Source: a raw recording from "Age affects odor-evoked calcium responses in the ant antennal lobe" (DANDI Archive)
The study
The authors image the antennal lobe of living clonal raider ants (Ooceraea biroi) and ask whether odour coding differs between young, nurse-like ants (about two weeks) and older, forager-like ants (about two months). Stimuli are five general odorants, two alarm pheromones (3% or 48% in paraffin oil) or the solvent.

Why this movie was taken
It is one routine trial of many, not chosen for its content. A 60-day-old worker (clonal line B) received 48% 4-methyl-3-heptanone, an alarm pheromone, triggered from 2.4 to 7.4 s. GCaMP6s reports calcium in Orco-positive olfactory sensory axons in the glomeruli. Right antennal lobe; up lateral, right anterior (display may be rotated or mirrored). Top row: mean of 4 planes 25-70 µm deep; bottom: 4 planes 85-130 µm deep. Left: fluorescence, contrast fixed separately per row. Right: dF/F against the first 3 volumes (dark grey none, brighter a rise, black a fall). 40 volumes, 1.21 s apart, 0-47.18 s; 0.385 µm per pixel. Only 8 of 33 planes are used, so some glomeruli are missed. Planes are aligned in x and y only: depth shifts can cause flicker or mottling, and bleaching slow dimming.

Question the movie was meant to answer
Does calcium in the antennal lobe change around the odour, and if so where, when and for how long?

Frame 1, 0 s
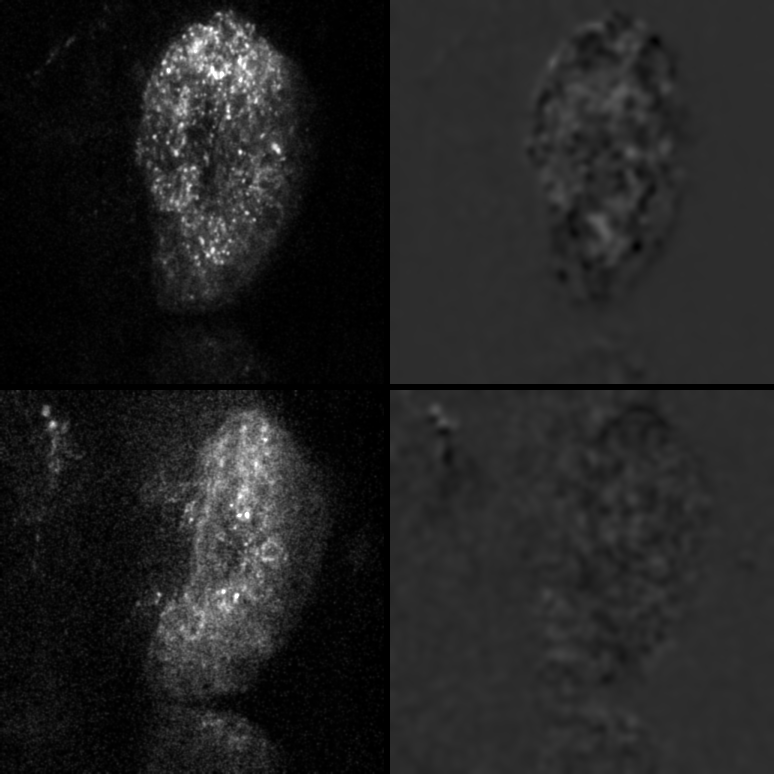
The antennal lobe is the ant's first olfactory relay. Sensory neurons in the antenna send axons here, and in insects generally, axons from neurons sharing a receptor converge on the same glomerulus, where they synapse onto projection neurons and local interneurons. Clonal raider ants have about 500 glomeruli, reflecting their expanded odorant receptor family. Because GCaMP6s sits in the Orco-positive sensory axons, it reports presynaptic calcium, the input to the lobe rather than its output. When 4-methyl-3-heptanone binds its receptors, Orco-containing channels should depolarise the neurons, and spikes should open calcium channels in their terminals. The trial asks which glomeruli this recruits, and for how long.

The lobe is now at rest, over two seconds before the odour trigger. Resting calcium and indicator make axons visible as dense puncta in the shallow planes, probably varicosities or concentrated indicator. Deeper, a few ring-like profiles suggest axons ending around glomerular rims. The separate labelled tissue beyond the medial end is possibly the opposite lobe. The dF/F shows only fine mottling, with a weak patch toward the medial end of the shallow planes; no glomerulus stands out clearly. Since this volume is part of the baseline, near-zero change is expected, and the mottling sets the noise level a response must exceed.

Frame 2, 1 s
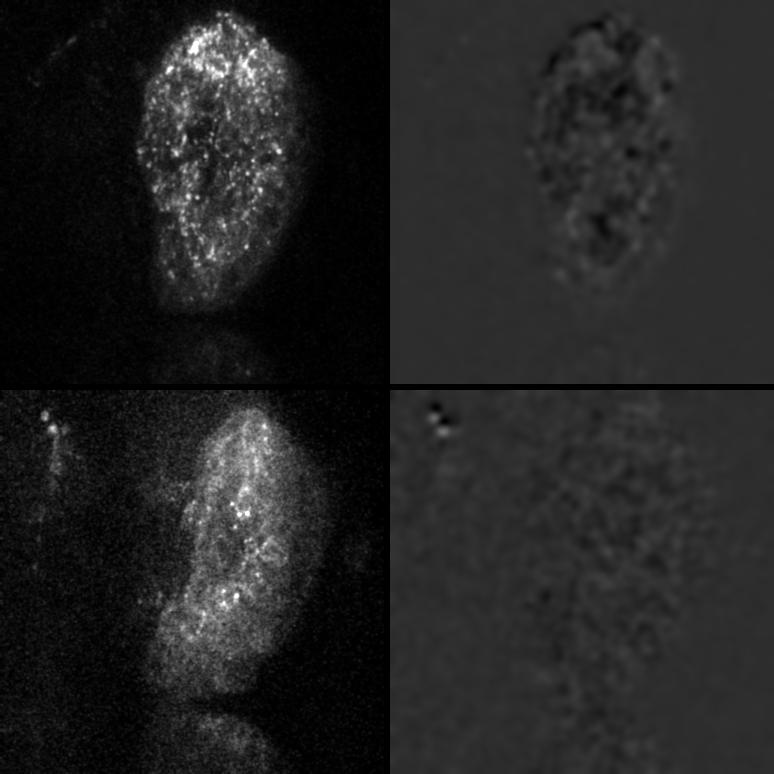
The sensory axons are still at rest, with the odour trigger more than a second away, and no glomerulus has switched on. The weak patch near the medial end of the shallow planes has turned from a slight rise to a fall, so the earlier brightening there was not a sustained calcium signal. Because this volume is also part of the three-volume baseline, a high value in one volume pushes the others below zero.

The axonal puncta in the shallow planes have also changed their pattern, with some fading centrally while others stand out nearer the margin. That is more like a small depth shift, perhaps from brain movement, bringing different varicosities into the planes than a change in firing. Olfactory sensory neurons in other insects do fire spontaneously, so a small contribution from that can't be excluded. The deeper glomeruli stay close to baseline, so a real response should be easier to recognise there.

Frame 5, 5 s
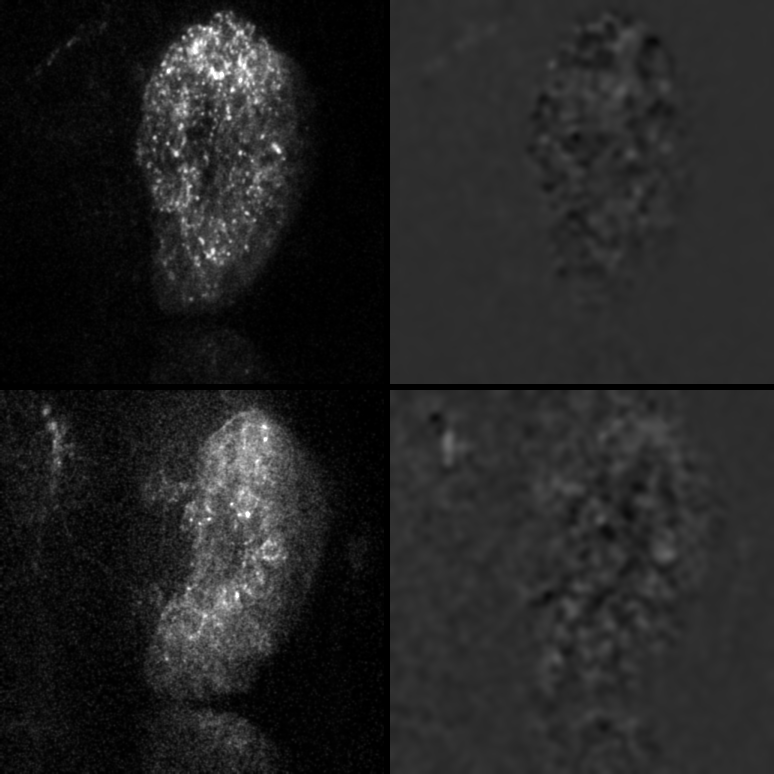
The alarm pheromone has been on for about 2.4 s, and one deep glomerulus may be starting to respond. Midway along the lobe near its anterior side, the axons forming one of the ring-like profiles show a faint dF/F rise about a second after the trigger, which becomes a compact patch by now. If real, it probably means that sensory neurons sharing a receptor for 4-methyl-3-heptanone are firing and calcium is entering their terminals. Odour travel and slow GCaMP6s kinetics could explain the gradual onset. Earlier work in this ant found that alarm pheromones recruit few glomeruli, so such a focal signal would fit.

The evidence is still weak, because the deep lobe has become more mottled and its lateral rim brightened as an arc, suggesting a depth shift that could also brighten this profile. The shallow axons show only mixed rises and falls, with no clear response. Persistence of the patch would favour calcium entry.

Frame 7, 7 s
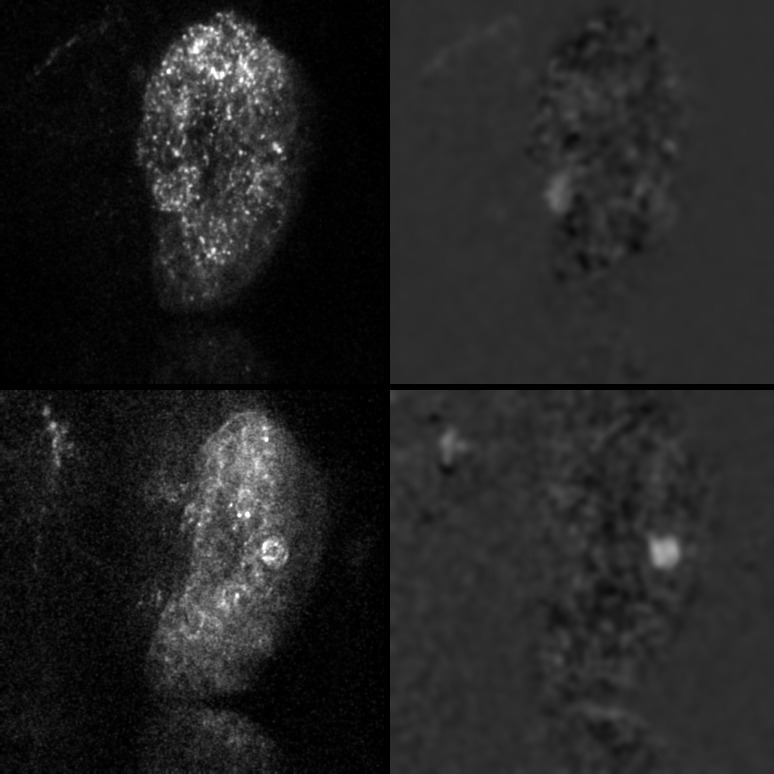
The alarm pheromone is now clearly driving the deep glomerulus, settling the earlier doubt. Its dF/F has risen in each volume since 5 s while the rim arc that suggested a depth shift has faded, so calcium entry into the axon terminals is the better explanation. The signal fills a compact, sharply bounded patch, and the axons stand out as a ring with bright puncta inside, as expected if many terminals of one receptor type fire together. The steady climb probably reflects sustained firing, with calcium and slow GCaMP6s signal building up while the odour lasts.

A second, weaker patch has appeared in the shallow planes at the posterior margin, faint at 6 s and stronger now. It is probably another glomerulus whose neurons bind the pheromone less strongly or carry less signal, which could explain its later detection.

Most of the remaining lobe shows only mottling, so the input recruited in these planes is sparse. The odour is due to end almost immediately.

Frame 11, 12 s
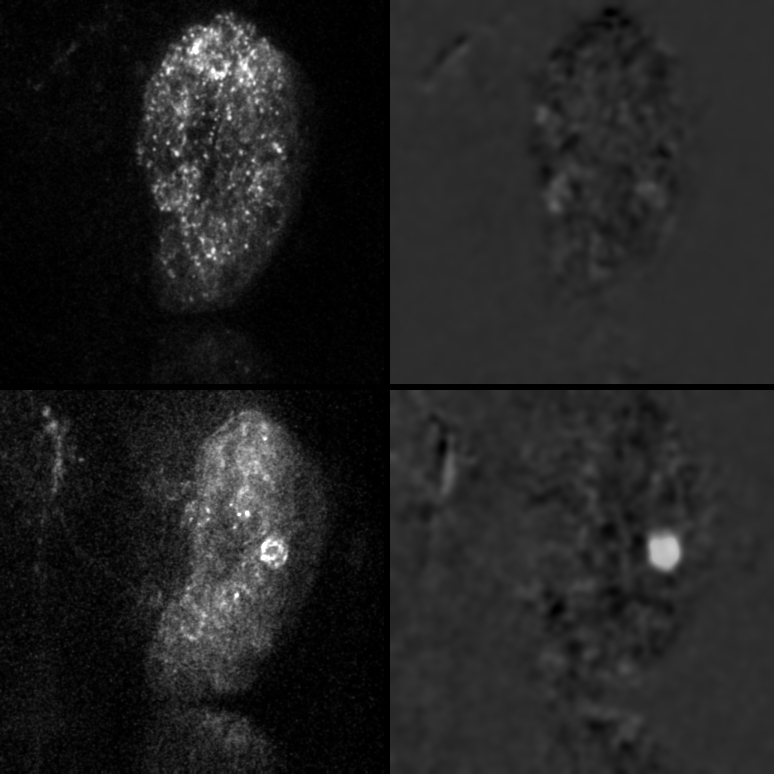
The deep glomerulus stays strongly active after the alarm pheromone switches off at 7.4 s. Its dF/F climbs steeply until about 10 s, then only creeps upward to 12 s with no visible decline, while the ring of axons brightens and the patch fills out without spreading to neighbours. GCaMP6s normally decays over a second or two, so nearly five seconds of persistence probably needs continued calcium entry. Pheromone lingering in the airflow or antennal sensilla could keep the receptors occupied at this high dose; prolonged firing or slow calcium clearance from the terminals could also contribute. The recording can't separate these.

The shallow posterior glomerulus behaves differently: its rise peaks at about 8 s, just after the odour ends, holds to about 10 s, then weakens and is now faint and broken up. If real, its neurons may need more pheromone and drop out sooner as the odour clears, or may adapt faster, though a depth shift could contribute. The rest of the sampled lobe shows little beyond mottling, so input remains focal.

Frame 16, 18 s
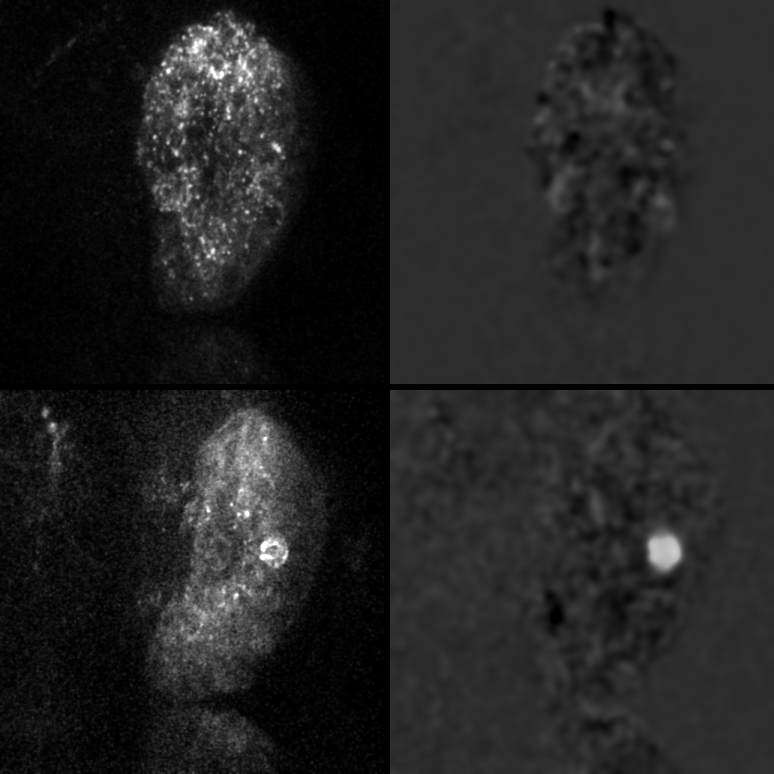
The deep glomerulus still holds its calcium high nearly 11 s after the alarm pheromone switched off, with no visible decay since 12 s and no spread to neighbours. Its axons still form a bright ring with puncta inside. That plateau, at nearly double the resting fluorescence, far outlasts normal GCaMP6s decay, so its sensory neurons are probably still being driven by lingering pheromone, or their terminals clear calcium very slowly. The dF/F display is compressed at these levels but not at its ceiling, so a large decline would show. Labelled tissue outside the lobe showed paired rises and falls, a sign of movement, that faded by 17 s while the glomerulus stayed constant, so movement does not explain its signal.

The shallow posterior glomerulus did not simply drop out, as I suggested earlier: its patch strengthened again around 15-16 s, then weakened by 18 s. Weak fluctuating input or depth shifts could cause this. A fainter patch near the shallow anterior margin is equally uncertain. Recruitment otherwise remains focal.

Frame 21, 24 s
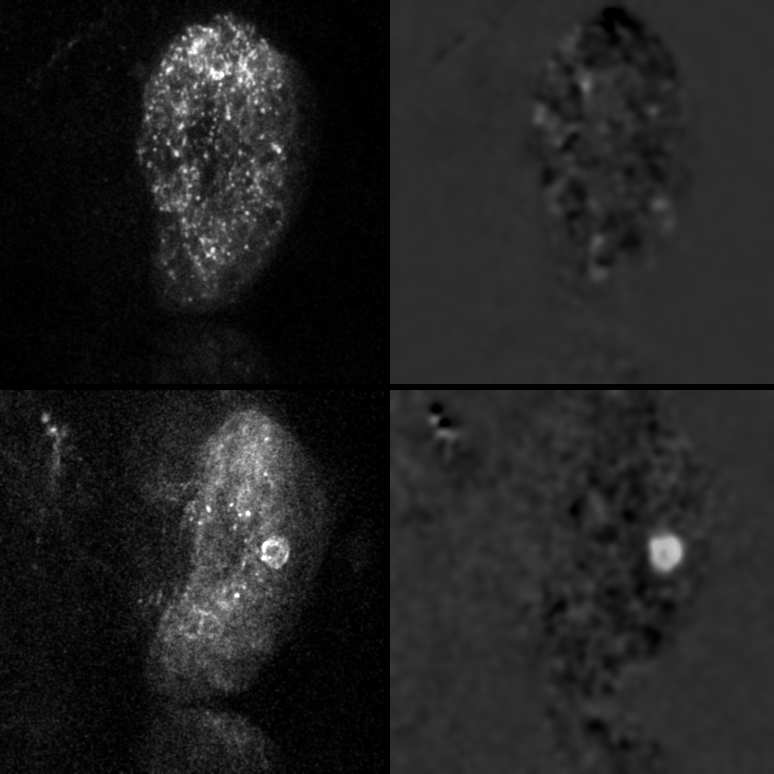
The deep glomerulus is still strongly active almost 17 s after the alarm pheromone switched off, and may only now be starting to decline. Its dF/F stays flat to 23 s. At 24 s it drops slightly, with a small dip near its centre, and its axons show a cleaner ring with a dimmer interior. Inner terminals might be losing calcium first, but paired rises and falls in the labelled tissue outside the lobe return in the same volume, so movement could have changed which terminals are sampled. Spread of the dip over later volumes would favour real decay. The long plateau still fits lingering pheromone or slow calcium clearance.

The shallow posterior patch has sunk into the mottling, so its neurons have probably lost their weak drive, if they had one. The patch near the shallow anterior margin stays faint but recurs in place, which makes a weak response slightly more plausible. No other glomerulus has joined.

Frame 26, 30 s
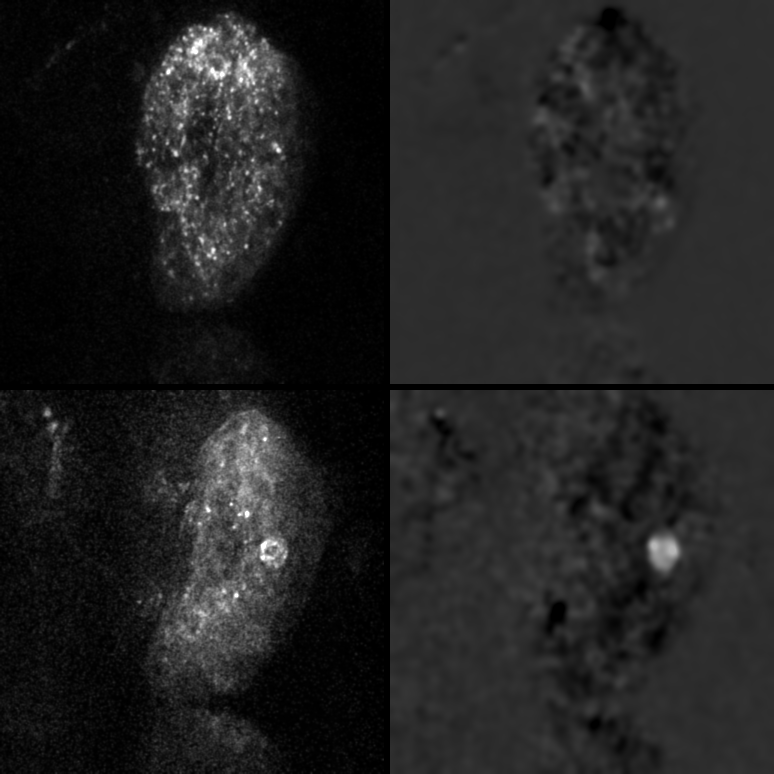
The deep glomerulus is now slowly recovering, yet its terminals still hold high calcium almost 23 s after the alarm pheromone switched off. Its dF/F patch dims and narrows steadily, and by 30 s the axons have lost about a quarter to a third of the excess fluorescence they held at 23 s. The rest of the deep lobe dims by only a few percent, so bleaching explains little of this, although a small depth shift could contribute. The central dip at 24 s did not spread steadily outward, which weakens my idea that inner terminals recover first. Gradual loss of lingering pheromone, or slow calcium clearance, could produce this decline.

A small spot at the posterior margin of the deep planes falls below baseline. It was already dark for much of the time from 8 to 19 s, nearly vanished at 22-23 s, and has now darkened again. Inhibition of axon terminals is possible, but its edge position and the ongoing movement make a shift of the tissue more likely. The shallow anterior patch persists faintly, still short of a convincing response, and no other glomerulus has clearly joined.

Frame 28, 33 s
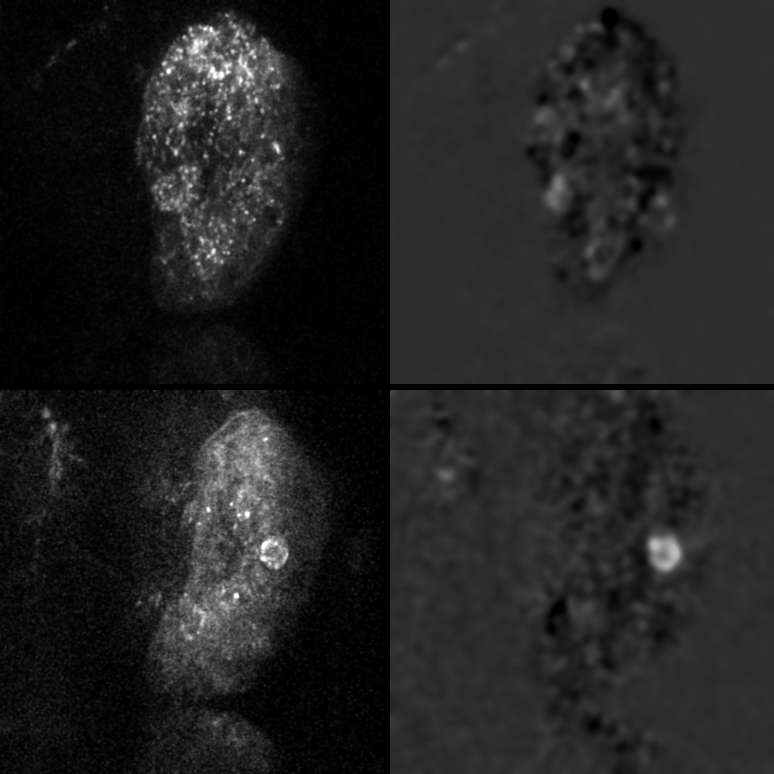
The deep glomerulus still holds high calcium about 25 s after the alarm pheromone switched off, and its slow recovery has not clearly advanced. Its dF/F patch is full at 31 s, then shows a dimmer centre at 33 s as its axons resolve into a cleaner ring. The same change came and went at 24 s, and again the labelled tissue outside the lobe shifts, so a different optical slice through a rim-rich glomerulus is more likely than inner terminals losing calcium first. Lingering pheromone or slow calcium clearance still fits the persistence.

The shallow posterior patch returns at 31 s and remains at 33 s, over a rounded cluster of puncta that looks like one glomerulus. This weakens my suggestion that its neurons had lost their drive. Renewed weak firing is possible, but the mottling sharpens across the shallow lobe at 33 s, and a faint ring stands out medially, so a depth shift probably contributes. The deep posterior dark spot persists.

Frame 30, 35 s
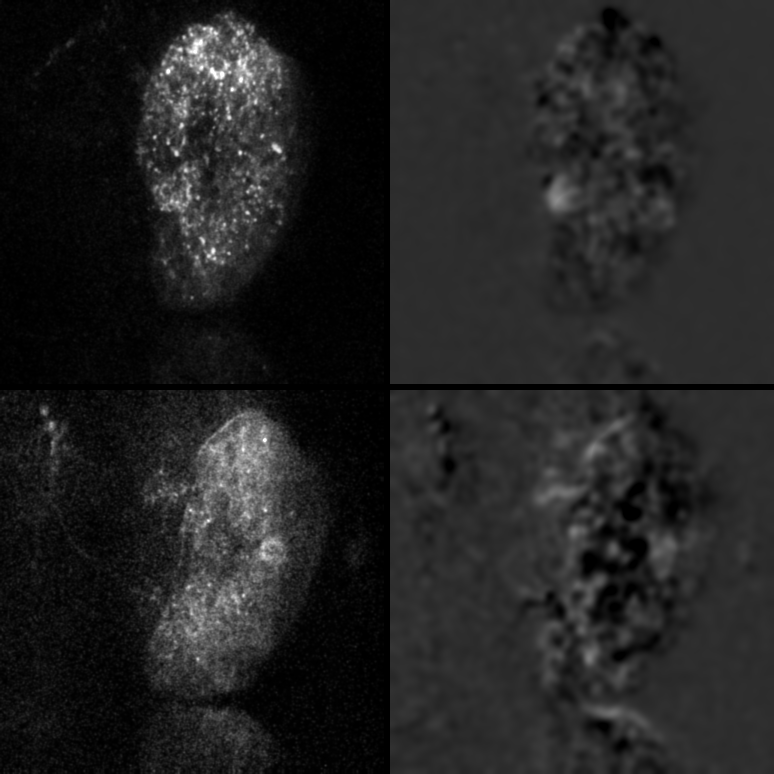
The brain has probably moved abruptly in depth, so the deep glomerulus's sudden dimming should not be read as its sensory neurons switching off. Its terminals still hold high calcium at 34 s, almost 27 s after the alarm pheromone ended, with the dF/F patch full again. That further weakens the idea that inner terminals recover first. By 35 s, one volume later, the patch is a faint smear and the axons form a smaller, duller ring. After so slow a decline, a collapse this fast is unlikely to be calcium clearance alone. Resting puncta elsewhere in the deep lobe vanish in the same volume, while the lobe's rim, fibres beside its posterior margin and the edge of the neighbouring labelled tissue brighten. Muscle or gut movement in the living ant could cause this.

The shallow posterior glomerulus keeps its moderate rise and looks fuller, making renewed or persistent weak input more plausible, though the same shift could contribute. If the deep signal returns with the original plane, movement is confirmed.

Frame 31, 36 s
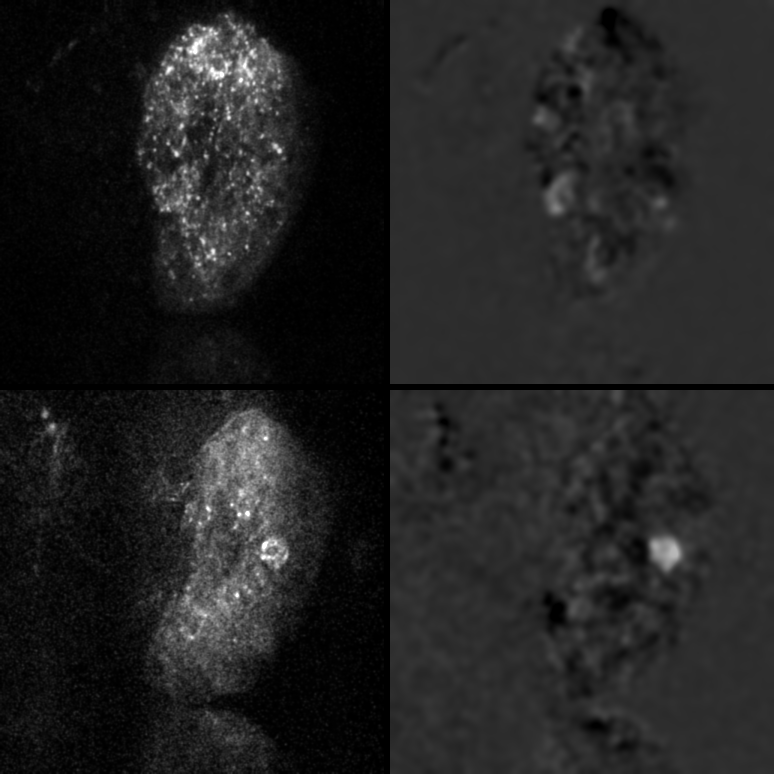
The deep glomerulus's sensory terminals still hold high calcium nearly 29 s after the alarm pheromone switched off, which confirms that the loss at 35 s was brain movement. Within one volume its dF/F returns as a compact, filled patch, and its axons again form a crisp ring with puncta inside. Resting puncta elsewhere in the deep lobe reappear at the same time, while the bright lobe rim and posterior fibres fade, so the tissue has largely returned to its original depth. Renewed firing is a poor explanation, since the odour response itself took several seconds to build. Lingering pheromone or slow calcium clearance still fits this persistence.

The shallow posterior glomerulus keeps a rise through the return, but it is weaker and more crescent-shaped, so weak input remains possible. Small new rises beside falls elsewhere in the shallow lobe are more likely residual displacement than newly recruited glomeruli.

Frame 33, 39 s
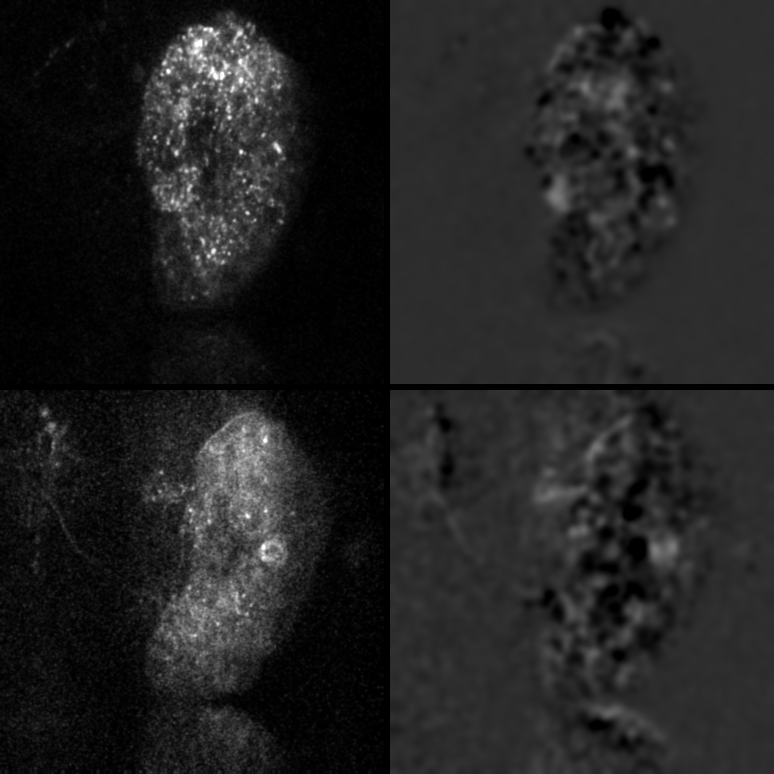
The brain has probably shifted in depth again, so the deep glomerulus's sudden dimming at 39 s is not good evidence that its sensory axons have stopped responding. At 38 s its terminals still hold high calcium, about 30 s after the alarm pheromone ended, with a full, sharply bounded patch. One volume later the dF/F is weaker and blurred, and the axons form a smaller ring with fewer puncta inside. As at 35 s, resting puncta elsewhere in the deep lobe fade while the lateral rim, posterior fibres and edge of the neighbouring labelled tissue brighten. This repeat suggests recurring movement, perhaps from muscle or gut, that moves the glomerulus partly out of the sampled planes. Its rise remains visible, so some calcium elevation probably persists, but its size can't be judged in this volume.

The shallow posterior glomerulus keeps a modest rise throughout, consistent with weak input. The broader lateral rise that appears with the movement is probably displaced resting axons rather than newly recruited glomeruli.

